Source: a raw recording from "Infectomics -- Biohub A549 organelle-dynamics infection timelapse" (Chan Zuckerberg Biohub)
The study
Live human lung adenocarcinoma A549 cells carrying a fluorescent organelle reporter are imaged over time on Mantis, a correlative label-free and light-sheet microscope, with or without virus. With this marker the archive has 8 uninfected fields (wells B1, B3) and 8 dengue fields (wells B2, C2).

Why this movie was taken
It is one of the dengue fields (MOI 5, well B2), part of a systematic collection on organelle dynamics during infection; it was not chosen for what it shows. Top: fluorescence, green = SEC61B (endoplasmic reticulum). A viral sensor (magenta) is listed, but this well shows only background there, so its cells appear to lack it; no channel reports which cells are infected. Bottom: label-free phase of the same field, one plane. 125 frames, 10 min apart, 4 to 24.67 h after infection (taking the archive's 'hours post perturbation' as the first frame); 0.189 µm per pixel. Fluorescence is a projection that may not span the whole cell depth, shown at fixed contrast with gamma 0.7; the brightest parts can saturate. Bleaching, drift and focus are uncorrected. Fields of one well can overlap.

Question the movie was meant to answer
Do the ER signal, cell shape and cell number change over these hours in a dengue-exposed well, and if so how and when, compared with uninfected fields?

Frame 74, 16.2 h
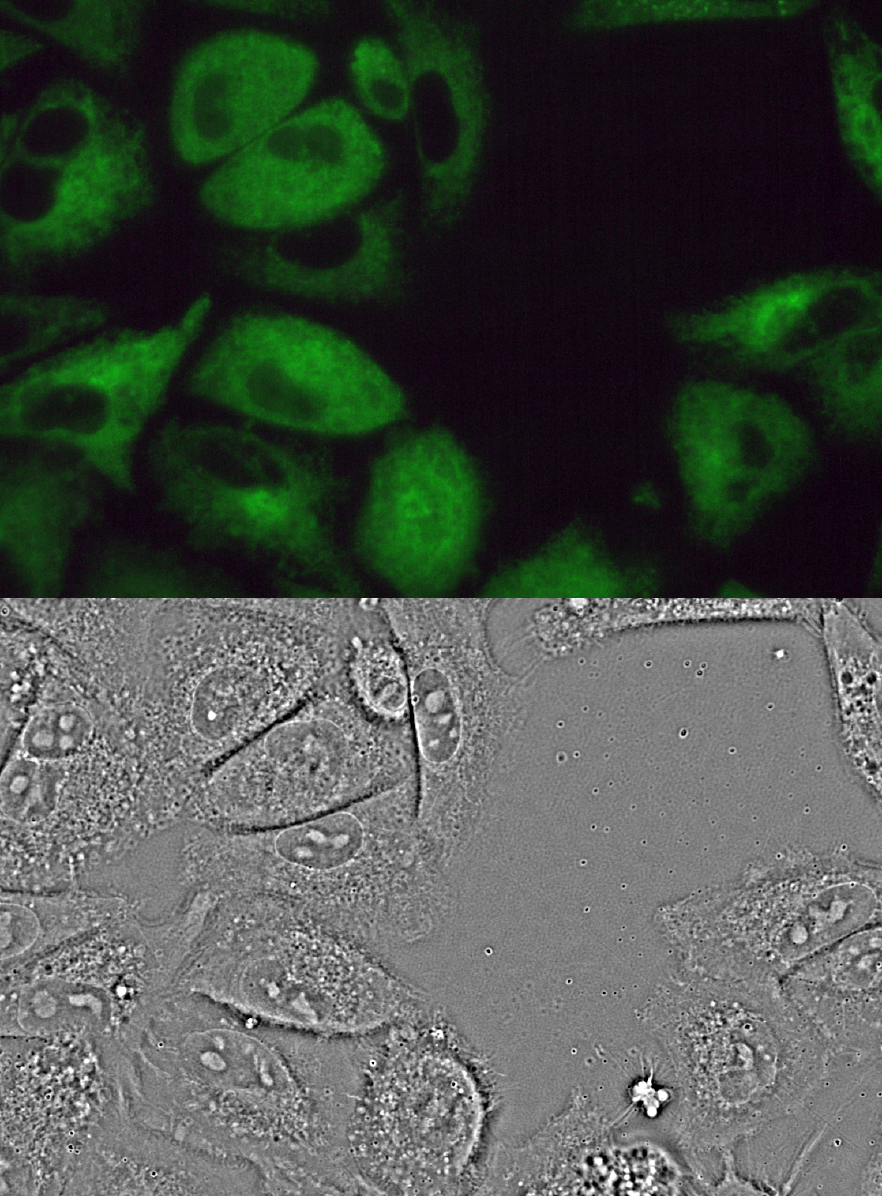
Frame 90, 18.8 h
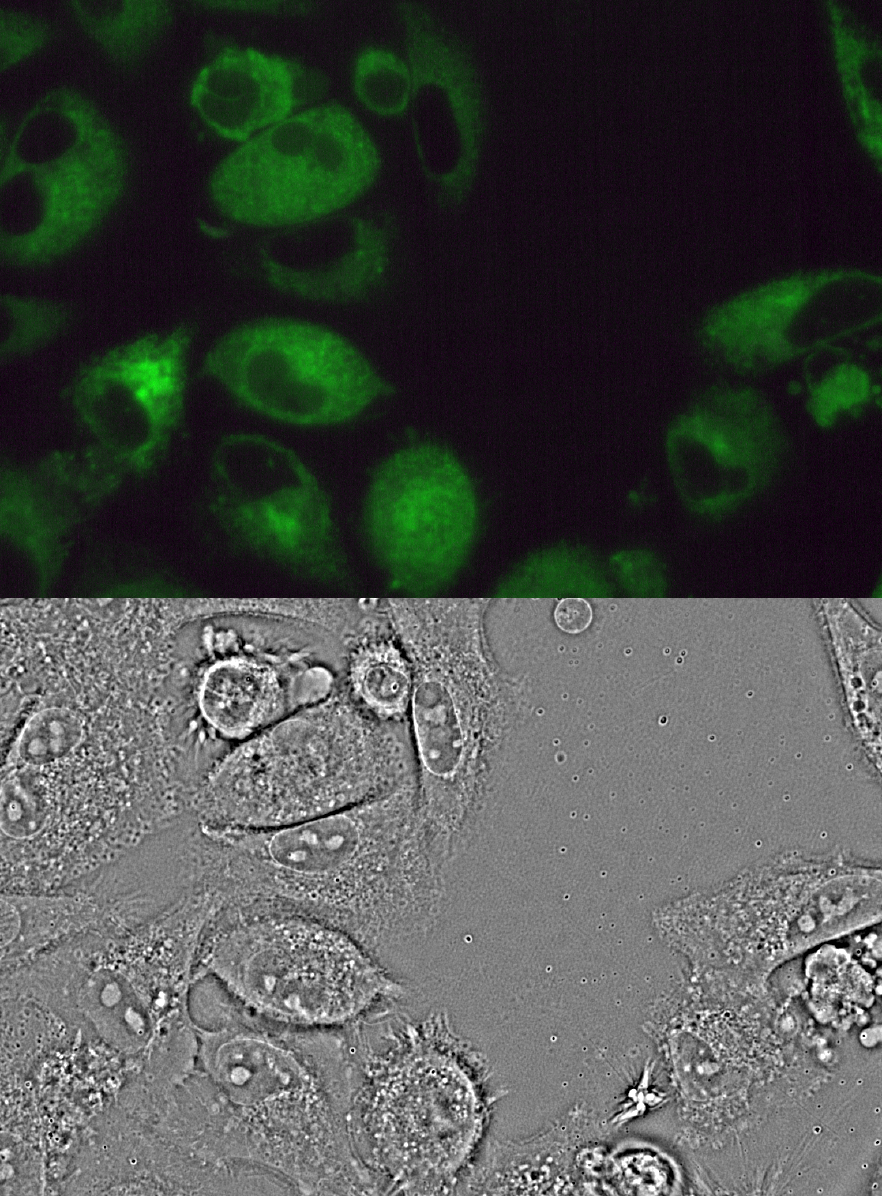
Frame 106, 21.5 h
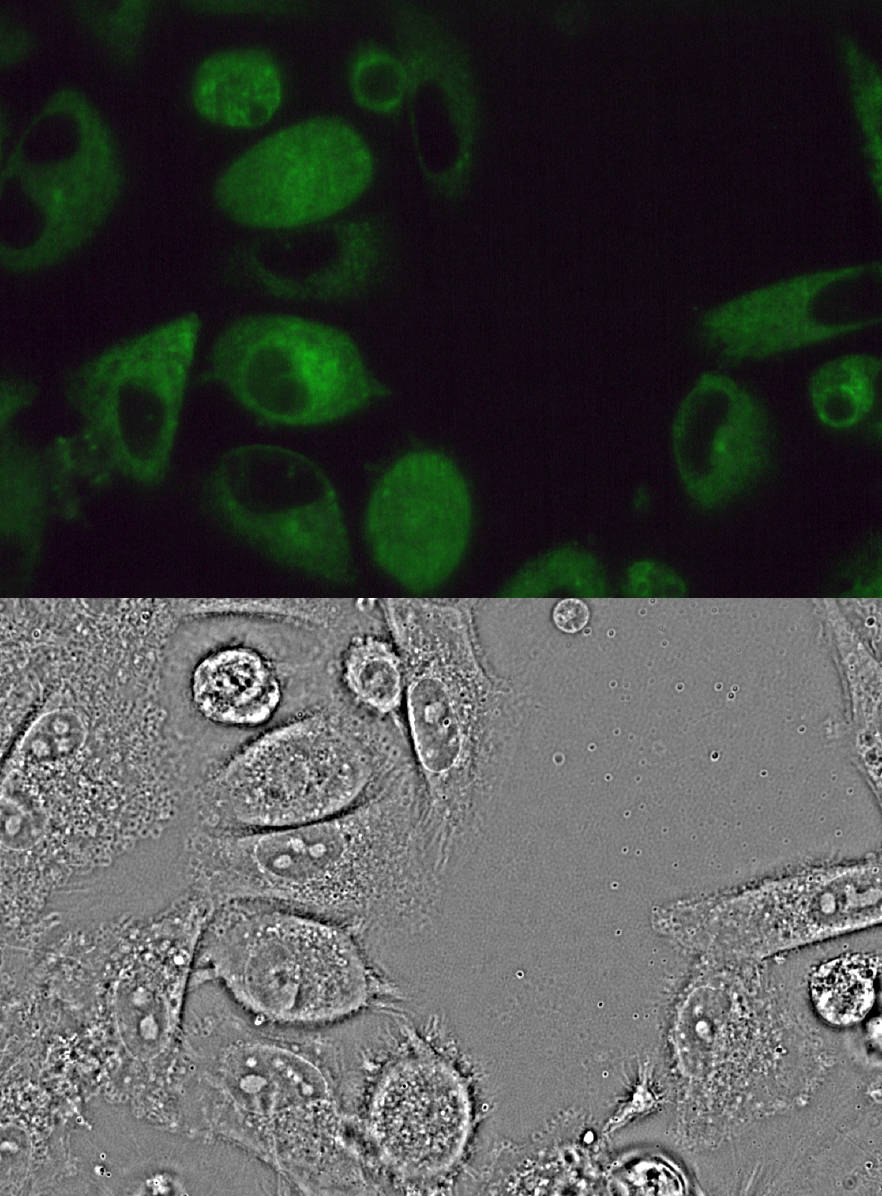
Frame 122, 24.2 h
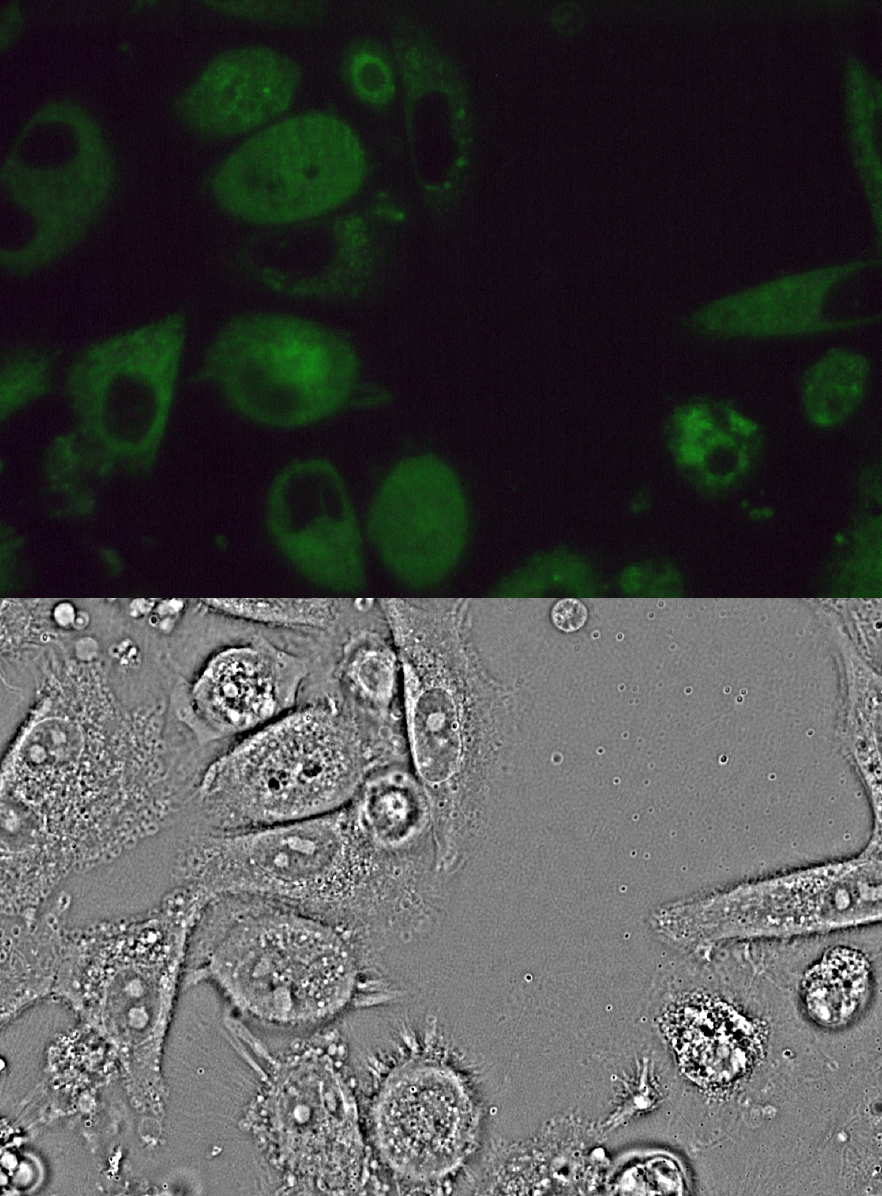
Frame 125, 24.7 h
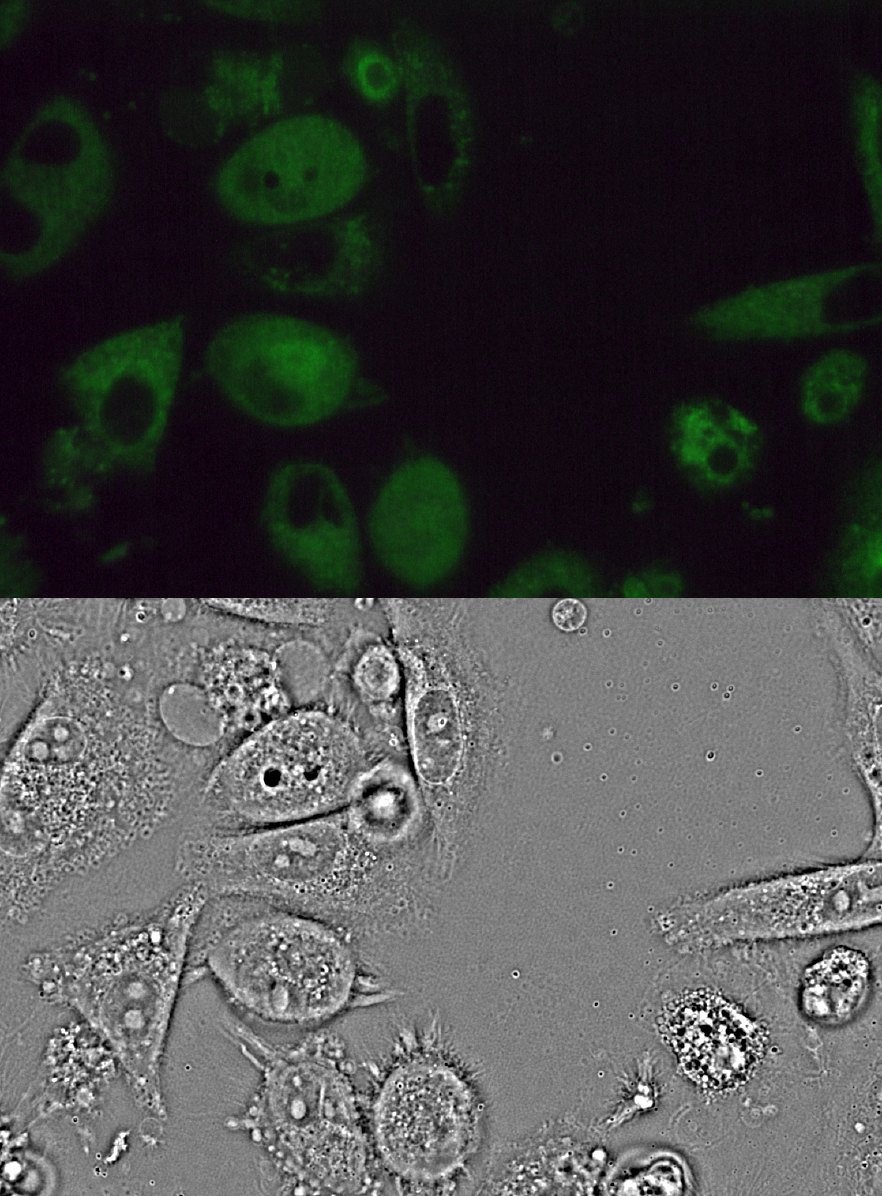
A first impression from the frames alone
A spread, surviving cell loses its nuclear SEC61B shadow. Seen: the lobed nuclear space is clearly dark in SEC61B through about 17.5 h. It weakens from about 18.2 h, and by 21.0 to 21.5 h the cell is almost evenly filled, with only vacuoles excluded later. Phase shows it still attached, without rounding for division. Known: SEC61B is tail-anchored in ER membrane, so intact reporter should not fill the nucleoplasm. Inference: the cell may be thicker, with ER over the nucleus, or the plane may have shifted. A more interesting possibility is that the fluorophore has been cleaved from its anchor and has become soluble, by lysosomal, apoptotic or viral proteolysis. No finding here favours the viral option.

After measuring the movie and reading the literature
Nucleus slips out of the imaged slice
One cell's dark nucleus fades out of the ER picture most likely because the nucleus leaves the depth being imaged, since the same loss, and its reversal, is seen in an uninfected cell.

What is missing comes first: no z-stack, DNA marker or photobleaching is available, so nuclear depth is inferred, never measured.

SEC61B sits in the ER membrane, so a nucleus normally appears as a dark hole. In one attached cell of this dengue-exposed well that hole vanishes between about 18 and 21 h. The first reader offered two readings: the nucleus leaving the imaged depth, or the reporter being cut loose and filling the nucleus. The loss is real. The dark patch shrinks from 92 µm² (f88) to 56 (f94) and 22 (f100) and is gone at f104, while the level inside stays near 0.40-0.46 of cytoplasm. By eye it splits into two lobes and one closes first. The nuclear outline goes from the label-free image too. A dim neighbour keeps its dark nucleus.

The strongest evidence is an uninfected cell (B1_001000). Its shadow closes over f70-74, no nuclear shadow or phase outline is seen through f80-100, and both are back by f110-124, the shadow at nearly its earlier level (0.40 before, 0.44-0.45 after). A B2_000001 cell also closes and reopens to its earlier level. Clear return is thus 2 of 5 cells, loss without virus 2 of 5, and loss of the phase outline 3 of 3 examined. These cells were picked because they showed the loss, so no rate follows.

Several measurements went against a simple account. In 3 of 5 cells the level inside rose while the patch was still large; a sloping nucleus in a finite slab could do this, but so could leakage. Cell retraction accompanied closure in 2 of 5; in the other three the footprint hardly changed at closure. The named cell's footprint re-expanded by f120 with only a small shadow back, and its returning shadow includes a vacuole. The bottom cell never clearly recovered. I therefore drop retraction as the cause and the neighbour's death as more than a coincidence in time.

The projection could have produced the whole effect: the record says it may not span the cell depth, and that is the explanation I favour, at about 90%. Bright cells do show a half-filled nucleus from the first frames, which may be out-of-slab light or a small soluble pool; it is also present without virus. Engineered reporters that dengue protease frees into the nucleus exist (PMC9640912), and nuclear height is known to depend on cell shape (PMC12910434). Nothing here shows protease release. What remains is a caution: in this archive, a lost nuclear ER shadow should not be scored as an infection effect without depth data.

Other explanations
(a) Reporter freed into the nucleus (lysosomal, apoptotic or viral proteolysis), about 3%. For: near-uniform final fill; level rises during closure in 3 of 5 cells. Against: does not explain shrinkage at constant level in the named cell, loss of the phase outline (3 of 3), or return to the earlier level (2 of 5); a viral cause does not explain the uninfected cells (2).
(b) Nuclear envelope rupture, under 2%: also needs a soluble pool; resealing and export could reverse it, but not with the phase outline going and returning.
(c) ER piling over or under a nucleus that stays put, about 5%: would hide the shadow, but the phase outline also goes.
(d) Whole-field focus or stage shift alone, about 1%: neighbours keep dark nuclei.
(e) Mitosis: no plate or two daughters in the named cell.
(f) Bleaching or saturation: total falls but neither closes a hole at a constant ratio.

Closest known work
PMC12910434 (opened in passages), nearest for the explanation: rounded, less-spread endothelial cells have vertically rounded, taller nuclei with a wrinkled lamina. Same: nuclear height depends on cell shape. Differs: endothelium, fixed z-stacks, no ER marker, no lost shadow.
PMC9640912 (opened in passages), nearest for the rival: engineered DENV reporter released from the ER to the nucleus by viral protease, from about 8 h. Same: live ER imaging with dengue. Differs: engineered cleavage site; here loss also occurs in uninfected cells. It corrects for non-specific nuclear signal in widefield images.
PMC10754076 (opened in passages): Zika gathers ER into perinuclear clusters; not a closing shadow.
PMC7354628 (opened in passages): DENV/ZIKV protease alters nucleoporins; a lead for leakage only.
Left as new: nothing biological; a caution for scoring this archive.

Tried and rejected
A check segmentation jumped between outlines; only its early ratios are used. A check areas have a floor from cell edges; areas are quoted from checks. Lobe trackers in checks lost the patch in many frames. The bleb-nucleus comparison in a check was not interpretable. In a check the bottom cell's patches merge with its thin margin, so its areas are rough; B2_000001's shadow is sometimes missed at the cell edge. Rejected as general claims after a check: that shadows close at constant level, and that retraction is needed.

